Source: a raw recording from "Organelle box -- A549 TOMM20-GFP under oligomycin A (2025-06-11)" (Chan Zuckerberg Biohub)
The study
Live, uninfected A549 human lung adenocarcinoma cells, endogenously GFP-tagged at TOMM20 (mitochondrial outer membrane), were given oligomycin A (0.5 or 5 µM), which blocks mitochondrial ATP synthase, or the vehicle DMSO, 3 h or 21 h before the first frame. Each of the six conditions has one well with nine fields; fields of one well may overlap and are not independent replicates.

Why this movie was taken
It is one field of well 06, 5 µM oligomycin A given 3 h before the first frame, from a collection comparing doses and treatment times with vehicle. It was not selected for what it shows and may be uneventful. Panels: top left, TOMM20-GFP; top right, brightfield, one plane; bottom left, nuclear stain; bottom right, GFP (green) merged with nuclear stain (magenta). Spinning-disk confocal, 0.349 µm per pixel. There are only three frames, at 3, 4 and 5 h after treatment, so cells can move, divide or detach unseen between them. GFP is a maximum projection that may not span the whole cell depth. Fluorescence has fixed contrast and gamma 0.7, and the brightest parts can saturate. Bleaching, drift and focus are uncorrected.

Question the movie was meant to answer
Between 3 and 5 h after 5 µM oligomycin A, do the TOMM20-GFP signal, the nuclei or the cells' appearance in brightfield change, and if so how?

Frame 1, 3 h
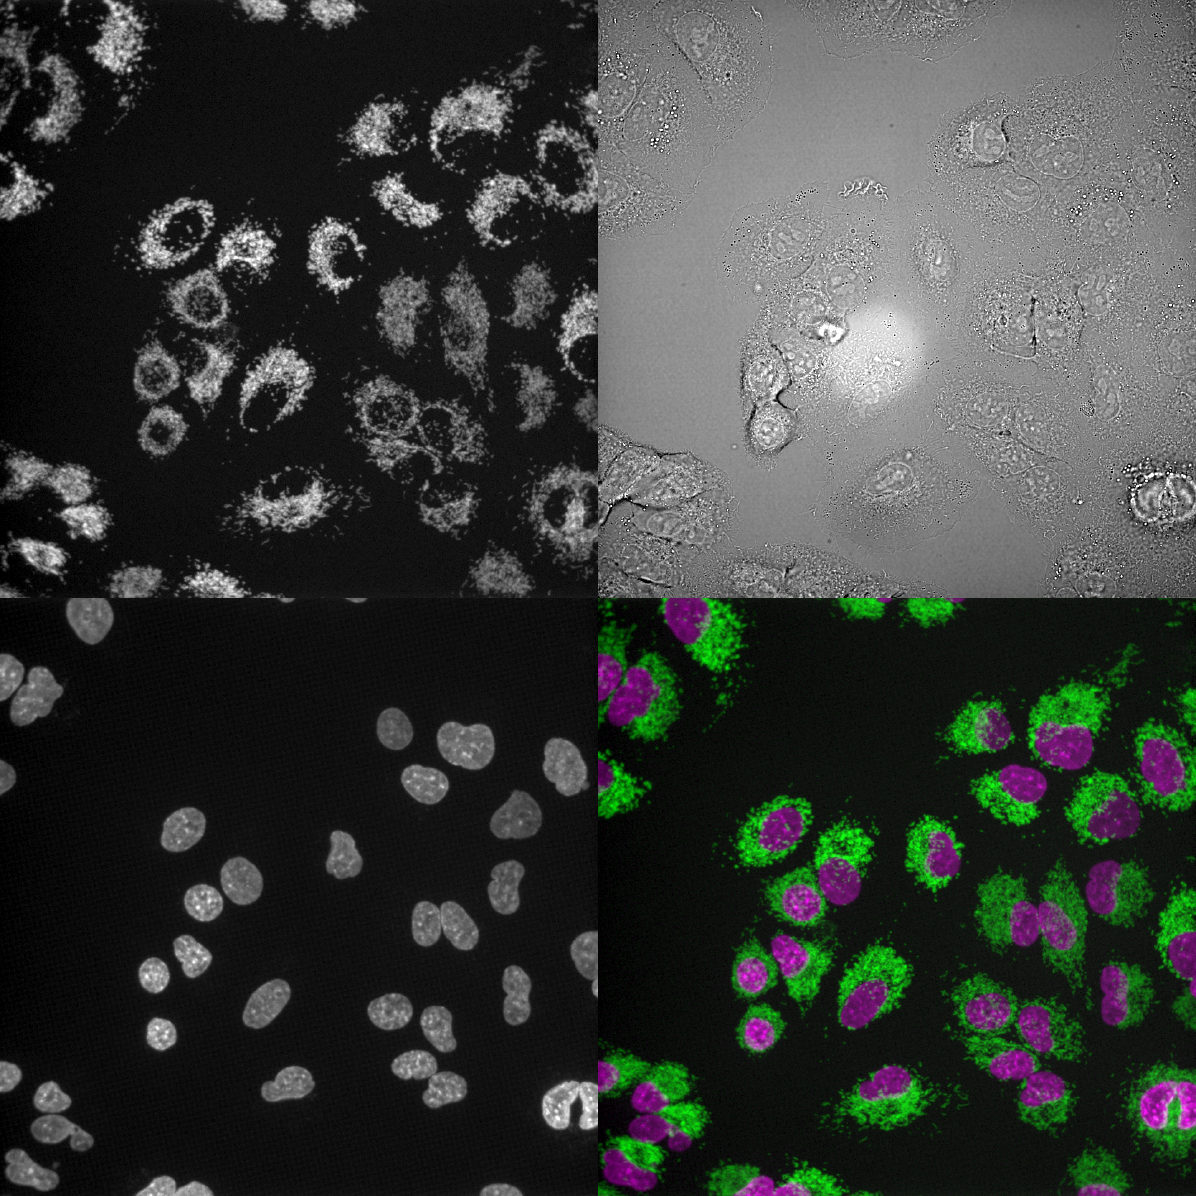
These A549 lung carcinoma cells carry GFP on TOMM20, an import receptor of the mitochondrial outer membrane, so the signal maps where mitochondria lie and how they are shaped, not their membrane potential or ATP output. Normally the respiratory chain pumps protons out of the matrix and ATP synthase lets them back in to make ATP. Oligomycin blocks that return path through the enzyme's membrane sector. In human fibroblasts, respiration then falls to a leak, membrane potential rises, and by 4 h the fusion protein OPA1 is cleaved, ahead of partial fragmentation (PMC11089353).

Three hours into the block, the cells remain attached and mostly well spread, with thin margins in brightfield, so glycolysis is probably sustaining them. Their mitochondria appear as dense grains and short pieces, ringing the nucleus or massed on one side of it, with only scattered dots toward the periphery. Vehicle cells at the same 3 h hold longer, thread-like tubules spread through the cytoplasm, so fragmentation by the drug is likely, although each treatment has one well and projection blurs crowded tubules. TOMM20 level differs between neighbours. Most nuclei are smooth-edged, some indented or lobed; a few smaller, rounder ones stain brightly with chromatin foci. One granular, refractile cell at the field's edge holds two facing, bright nuclear masses, perhaps a binucleate cell or a recent division.

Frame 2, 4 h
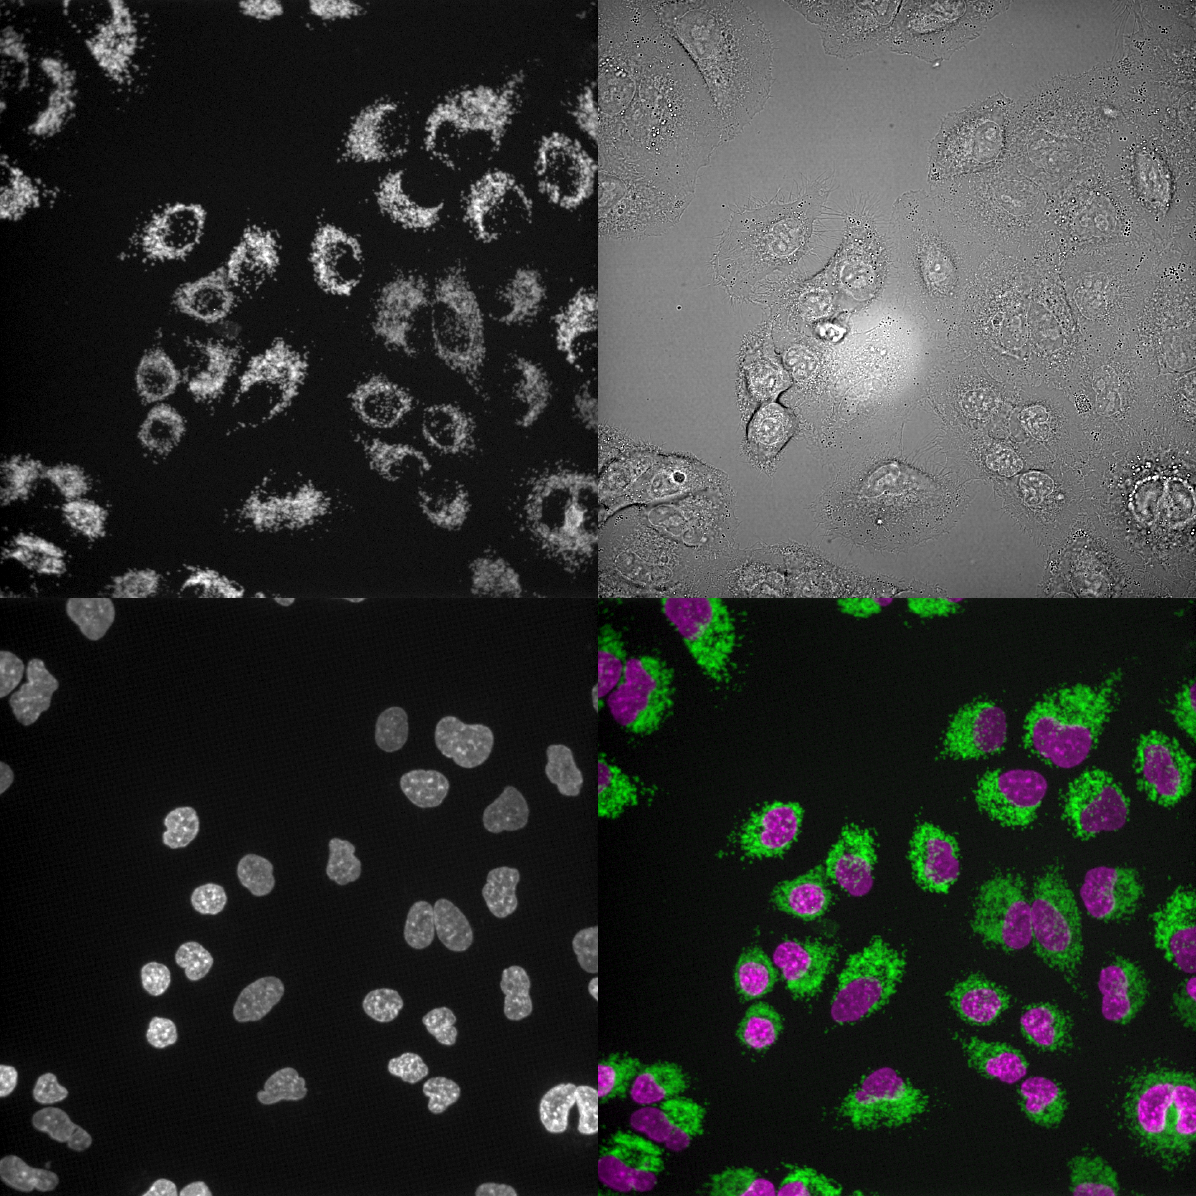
Nearly every cell begins drawing its mitochondria inward, and a subset also compacts its nucleus. The area occupied by TOMM20 falls by about 12% in the typical cell, and fine threads, probably retraction fibres, fringe several margins that were smooth at 3 h, so adhesions are being left behind as edges withdraw. In the cluster of four below the field's centre, mitochondria that spread toward one another have drawn into separate, tighter collars, and brightfield shows more sharply outlined, probably thicker perinuclear bodies. Their nuclei lose about a fifth of their area, with stronger chromatin foci; an isolated cell to their upper left changes similarly, its nucleus becoming indented.

Across the field 8 of 22 tracked nuclei shrink by more than 10%. Their stain brightens while its total stays nearly constant, which fits the same DNA in a smaller nucleus, perhaps because the cell relaxes its flattening grip or loses volume. Vehicle cells also draw in their mitochondria this hour, but few of their nuclei shrink, so only the early compaction points toward the drug. No nucleus breaks up, and small bright nuclei present at 3 h persist intact. TOMM20 keeps its local brightness; some short rods, as in a spread cell low in the field, become dots, so mitochondria shorten as well as move. The edge cell's facing nuclear masses barely changed, favouring a binucleate or deeply lobed state over recent division.

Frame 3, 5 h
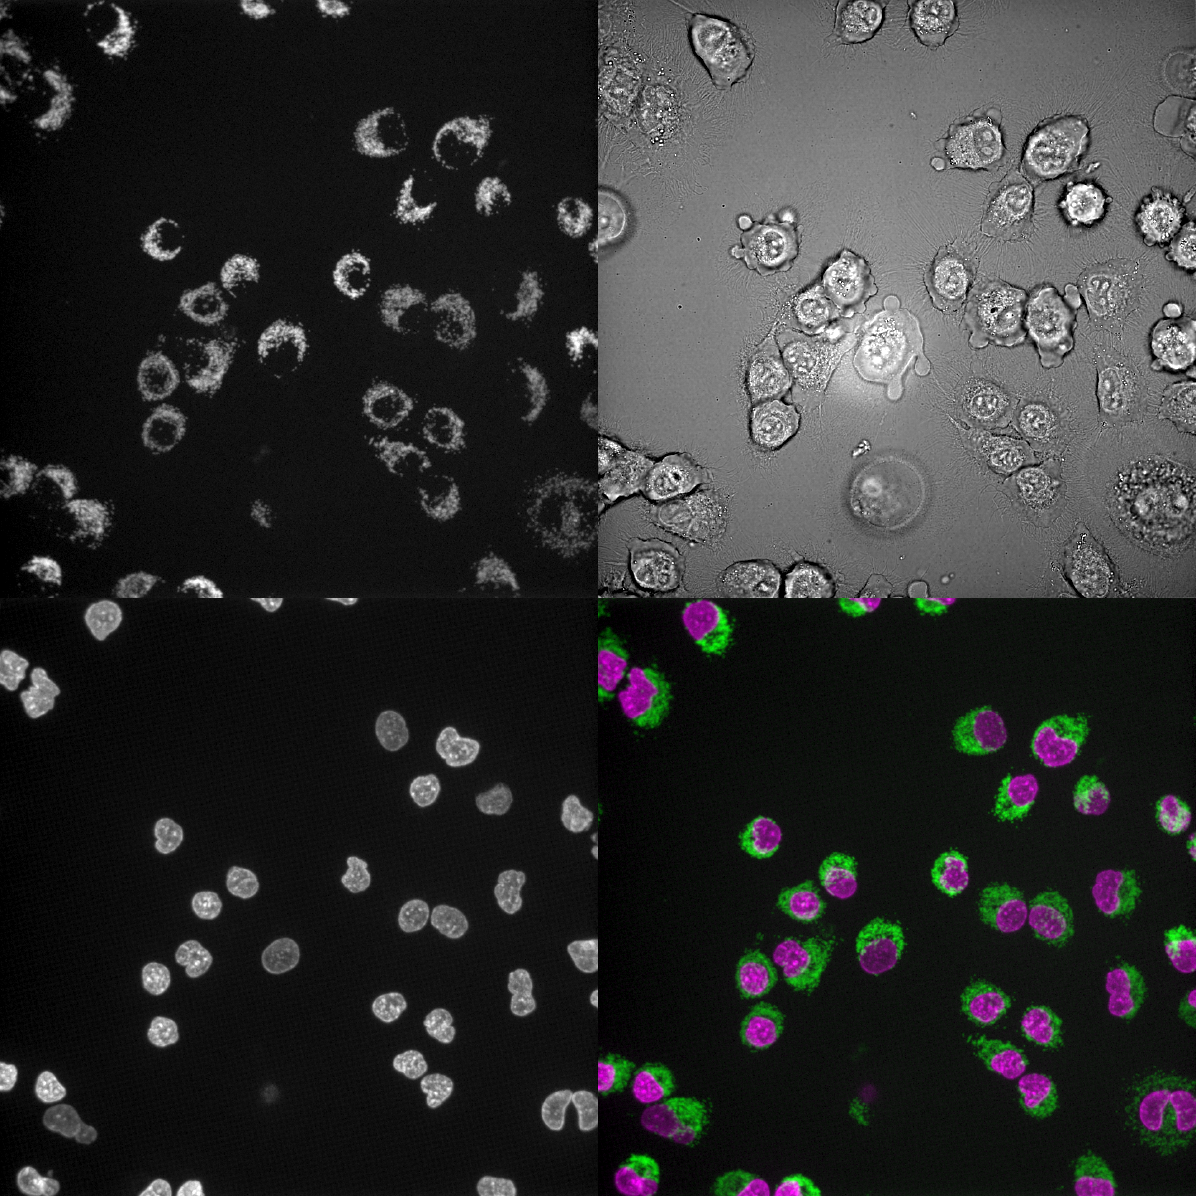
Between 4 and 5 h retraction turns into collapse across most of this population. Many formerly flat cells have rounded up inside halos of fine fibres, and several put out large, clear blebs, where the membrane has probably peeled from a contracting or weakened cortex. Their mitochondria have drawn into tight caps or collars, covering about half their 3 h area, and 20 of 22 tracked nuclei are now over 10% smaller than at 3 h. TOMM20 keeps its local brightness in most cells; its summed signal halves, as stacking in a thicker cell would make a projection do, so protein loss cannot be read from it.

A spread cell low in the field has become a pale balloon about 26 µm across, keeping only a trace of TOMM20 and nuclear stain, and a left-edge cell has left a similar ghost. Swelling with loss of contents suggests necrotic lysis, perhaps from failed ion pumping, though the blurred nucleus may also have lifted out of focus. Nuclei do not clearly fragment, but blebbing also fits early apoptosis. The binucleate-looking edge cell loses about 70% of its TOMM20 signal and much of its nuclear stain, perhaps failing too.

The cluster of four stays attached and unblebbed although its nuclei shrink further, so compaction did not foretell imminent death. Vehicle cells started on the same schedule also retract, round and compact their nuclei by 5 h, some with small blebs, so this collapse cannot be credited to oligomycin. The examined vehicle fields show no pale balloons, whereas a second field of this well has many, so swelling is the likelier drug effect.

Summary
Oligomycin blocks the proton path through mitochondrial ATP synthase, so A549 cells must rely on glycolysis for ATP. At 3 h most cells are attached and flat. TOMM20 marks dense mitochondrial grains and short pieces around or beside the nucleus, where vehicle cells hold longer tubules. By 4 h nearly all cells draw their mitochondria inward, retraction fibres fringe several margins, and about a third of tracked nuclei compact; the cluster of four below the field's centre shows this best. By 5 h many cells have rounded and several carry large, clear blebs, probably where membrane has detached from a contracting or weakened cortex. Mitochondria sit in tight caps or collars, and peripheral dots are fewer. A spread cell low in the field becomes a pale balloon with little TOMM20 or nuclear stain, consistent with necrotic swelling. Other cells, including the cluster, remain attached without large blebs. Vehicle cells of the 3 h set also round up and compact their nuclei by 5 h, so most of this collapse is not specific to the drug. Neither ATP nor membrane potential was measured.

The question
Largely answered for what changes, not for why. The area covered by TOMM20-GFP falls by about 12% per cell by 4 h and about half by 5 h, while local brightness barely changes (about 5% lower). Summed signal halves, but stacking in rounded cells can do this in a projection; real near-loss is confined to ballooned or ghost cells, with dimming in the binucleate-looking edge cell. Median nuclear area falls 7% by 4 h and 31% by 5 h (8, then 20 of 22 nuclei shrink by more than 10%), with brighter stain at similar total; none clearly fragments. Brightfield changes most, from flat cells at 3 h and mostly at 4 h to rounding, blebbing and ballooning at 5 h.

Compared with vehicle, three features stand out in this well: granular mitochondria already at 3 h, nuclear compaction by 4 h (1 of 31 and 1 of 23 nuclei in the two vehicle fields examined), and pale ballooning at 5 h, seen again in a sister field. Rounding and mitochondrial gathering do not: a 3 h vehicle field shows both nearly as strongly, and a 21 h vehicle field more mildly. Light damage, handling or culture stress may therefore drive much of the change, perhaps with oligomycin altering how cells fail. Each condition has one well.

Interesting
First, early nuclear compaction does not predict fate simply. The cluster of four compacts by 4 h yet stays unblebbed at 5 h, the isolated upper-left cell compacts and then blebs, and a touching pair right of centre blebs without compacting first. Compaction may be a survivable volume or tension response. Confidence is moderate; track many cells every few minutes with volume and ATP reporters.

Second, the large blebs show little or no TOMM20, while mitochondria stay beside the nucleus. Mitochondria may be tethered there or excluded from fluid-filled blebs. Confidence is moderate, because dim or out-of-focus mitochondria could be missed; use three-dimensional imaging with actin, microtubule and cytosolic markers.

Third, oligomycin may change the manner of failure rather than start it. Vehicle cells retract and round with small blebs, whereas this well adds large clear blebs and balloons; cells short of ATP may be unable to pump out ions and so swell under a shared stress. Confidence is low, since hourly frames hide the sequence, lifting out of focus dims signal and wells are single. Compare replicate wells with and without repeated imaging, adding a membrane-impermeant dye and a caspase reporter.

